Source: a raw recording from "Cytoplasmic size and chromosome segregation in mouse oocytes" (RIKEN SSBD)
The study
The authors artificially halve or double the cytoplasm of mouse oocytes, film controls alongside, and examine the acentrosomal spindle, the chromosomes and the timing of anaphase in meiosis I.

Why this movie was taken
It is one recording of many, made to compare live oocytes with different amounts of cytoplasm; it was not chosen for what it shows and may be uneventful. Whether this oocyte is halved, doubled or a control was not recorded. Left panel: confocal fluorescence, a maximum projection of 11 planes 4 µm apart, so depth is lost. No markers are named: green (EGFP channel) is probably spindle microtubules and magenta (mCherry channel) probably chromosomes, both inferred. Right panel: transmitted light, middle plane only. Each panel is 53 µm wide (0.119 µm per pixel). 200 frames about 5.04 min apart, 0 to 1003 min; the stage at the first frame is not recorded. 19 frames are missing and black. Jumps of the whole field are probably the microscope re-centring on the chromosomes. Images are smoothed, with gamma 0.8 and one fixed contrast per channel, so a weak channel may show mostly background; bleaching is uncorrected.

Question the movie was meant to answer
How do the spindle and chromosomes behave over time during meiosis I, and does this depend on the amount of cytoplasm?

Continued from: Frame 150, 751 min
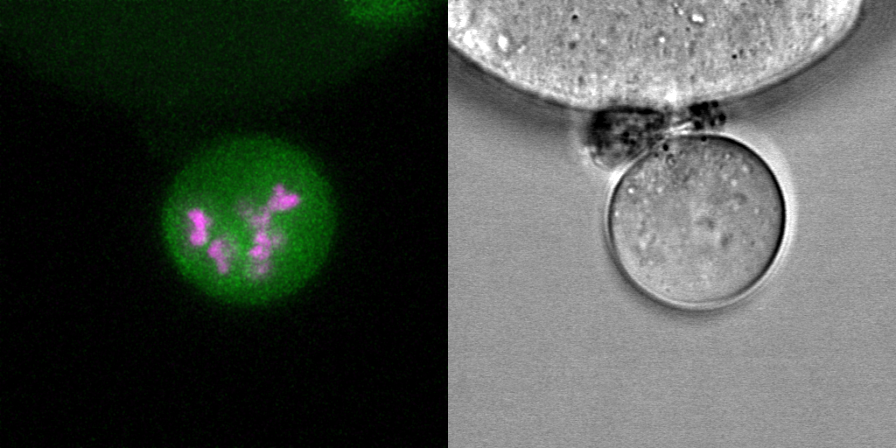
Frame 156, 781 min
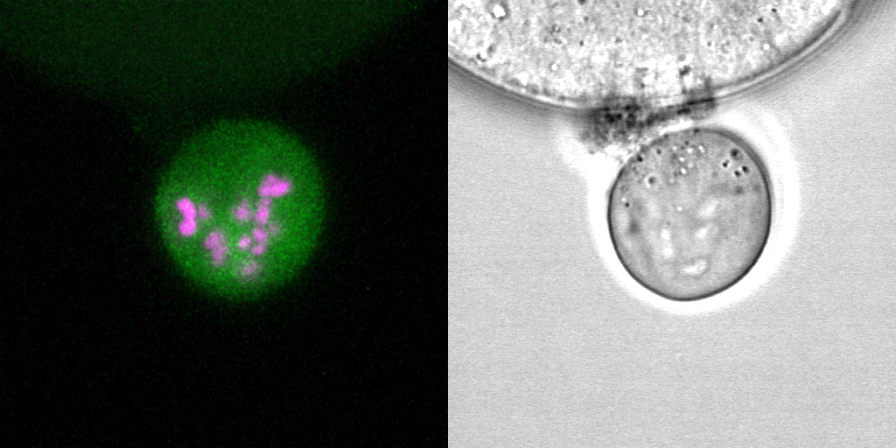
The polar body keeps its chromosomes condensed but has not built a working second spindle. Its two columns remain about 7-8 µm apart, so there is still no poleward separation. The column farther from the debris has loosened, resolving by 766-776 min into several separate rounded bodies that shuffle by a micrometre or two and overlap again at 781 min. This resembles small jostling or tumbling, perhaps with a few residual microtubules, rather than directed congression. The probable microtubule signal stays diffuse, and no nuclear border forms around the chromosomes, again fitting persistent Cdk1 activity.

The polar body's small vesicles or droplets lie mainly in its oocyte-facing half, with the chromosomes mostly in the other half. This polarity may be left over from extrusion, although a change of focal plane made the vesicles clearer. The cell's apparent shrinkage in transmitted light is also focal, because its fluorescent outline stays about 20-21 µm wide. It remains round and intact, with no sign of fragmentation.

The oocyte's chromosomes are out of view, so its arrest remains untested.

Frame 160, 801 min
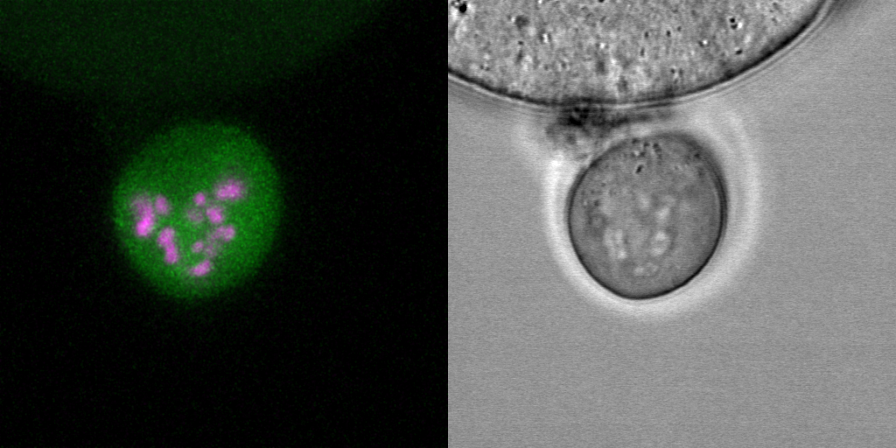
The polar body is holding still, with condensed chromosomes, no nucleus and no usable spindle. Its chromosomes keep nearly the same relative positions for 20 minutes, forming an open V whose arms are about 7 µm apart near the oocyte and meet at the far end. That joined shape argues further against two separating sets. The probable microtubule signal stays diffuse, so weak residual microtubules or simply stiff, crowded cytoplasm may be holding the chromosomes in place.

Individual bodies alternately sharpen and dim as the focal depth shifts, then reappear where they were. Some of the jostling I described at 781 min was therefore probably a depth effect.

The small vesicles keep moving, but they remain in the oocyte-facing half at every focal depth, which supports real cytoplasmic polarity. The polar body stays intact at about 20 µm and shifts together with the adjacent debris, so it has not drifted away from the oocyte. The oocyte's chromosomes remain out of view.

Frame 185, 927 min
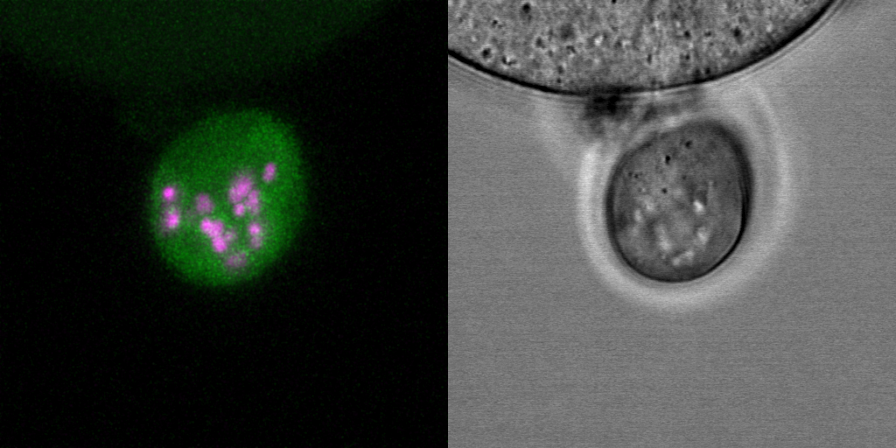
The polar body is still stuck in an M-phase-like state, with condensed chromosomes, no nucleus and only diffuse probable microtubule signal. Its chromosomes shuffle within the same open V rather than forming a plate or two receding sets. By 927 min a pair lies close to the cortex on one flank and a single body sits apart on the other, but the overall spread changes only from about 12 to 13 µm. This resembles loose drift without a spindle to align or pull them.

The cell has slowly become oval: its fluorescent width falls from about 20 to 18.5 µm, mostly after 842 min, while its length stays near 21 µm. Mild shrinkage, cortical contraction or a turn of an already non-spherical cell could explain this; there is no fragmentation.

Dark bodies visible around 887-907 min overlie chromosomes, so they are probably chromosomes at another focal depth, not new vacuoles. Vesicles remain in the oocyte-facing half, so the cytoplasmic polarity persists. The oocyte's arrest remains untested.

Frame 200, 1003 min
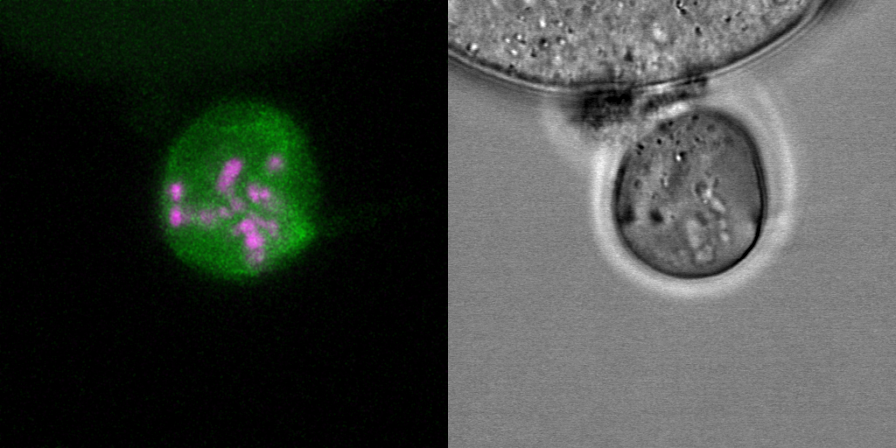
The polar body still holds condensed chromosomes without a nucleus or bipolar spindle, but its surface has changed. A thin, faint process is first detectable at about 958 min on the flank away from the paired chromosomes, is clear by 963 min and is still at least 10 µm long at 1003 min. The probable microtubule signal concentrates at its base from about 973 min, where the cell edge has a small kink. The process could be a membrane tether under tension or a microtubule-supported protrusion; free tubulin in a thicker cytoplasmic cone could also brighten its base, so polymer is unproven.

Inside, the open V has dissolved: most bodies cluster in the half away from the oocyte, a rod-shaped group about 4 µm long lies nearer it, and the pair stays at the cortex. The spread remains near 13 µm, consistent with undirected rearrangement. The cell has regained some roundness, its width rising from about 18.4 to 19.3 µm by 958-968 min as the process appeared; a small turn of the cell could explain both.

The oocyte's metaphase II chromosomes were not seen after 731 min, so its arrest was not tested further, and this one oocyte cannot by itself reveal an effect of cytoplasmic volume.

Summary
The oocyte left prophase arrest at 10-15 min, when its germinal vesicle broke down, and its chromatin had resolved into probable bivalents by 45 min. Microtubules spread among them after 30 min, presumably by chromatin-driven nucleation and organizing-centre activity, then elongated into a bipolar spindle near 40 µm long at 116-146 min. The spindle later shortened to about 25 µm as bivalents passed from an open ring (247 min) into a loose belt (by 292 min), and it came closer to the cortex (186-277 min). Homologs separated between 474 and 479 min, presumably after APC/C freed separase. The spindle was then parallel to the cortex; the division axis swung outward, one set left in a polar body, and the sets crept apart to 32 µm by 570 min. A second spindle had formed by 590 min without an intervening nucleus, and its chromosomes formed a plate by 640-645 min. Sister chromatids were still together at 731 min, when the oocyte's chromosomes were last seen. The polar body assembled an oval microtubule mass that dispersed after 650 min, and kept condensed chromosomes to 1003 min.

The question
The movie answers the first half partly and the second barely. Meiosis I spindle assembly was slow, bivalents congressed into a belt that never flattened (about 9-10 µm thick, 292-474 min), and anaphase began about 465 min after germinal vesicle breakdown. One chromosome lagged but appeared to rejoin its set by 499 min. Overlap and lost depth prevent counting, so correct segregation is unproven. Checkpoint activity was not measured. The cortex fits a circle about 75 µm across, so this oocyte probably has near-normal volume (mouse oocytes are 70-80 µm, PMC4728387). Two companion oocytes measure 58-61 µm, about half that volume. Their metaphase I spindles were narrower (16 against 20 µm) at similar length, and their belts shorter and thinner (17 by 7-8 against 20 by 9-10 µm), while their anaphases, at 417 and 498 min of recording, fell either side of 479 min here. Three oocytes of unrecorded treatment cannot establish an effect; matched groups are needed.

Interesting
1. The spindle entered anaphase alongside the cortex, and bulges formed beside both chromosome sets before one shrank (484-499 min). Both smaller companions also raised two bulges. In anaphase II, furrow contraction and chromatin attraction to the cortex rotate the spindle (PMC8448345), and in meiosis I, movement after anaphase onset can make up for failed earlier migration (PMC6168559). The bulges are clear; the mechanism here is uncertain, because whole-oocyte rolling contributes. Imaging actin and myosin with a cortical landmark, and inhibiting Arp2/3 or myosin at anaphase, would test it.

2. The polar body's microtubule mass dispersed while its chromosomes stayed condensed and the oocyte kept a spindle. In one companion, the polar body instead built a spindle with a plate and held it for about 4 h. Cdk1 activity may persist while microtubule assembly fails. The contrast is fairly certain, its cause is not. A Cdk1 activity sensor, tubulin staining and a Ran-GTP reporter could separate the possibilities.

3. The larger oocyte had the wider spindle and the looser chromosome belt in meiosis I. More cytoplasm may supply more spindle material and leave chromosomes less tightly aligned. I am only moderately sure, since tilt affects belt thickness and there are three cells. Three-dimensional tracking in oocytes of measured volume would test it.

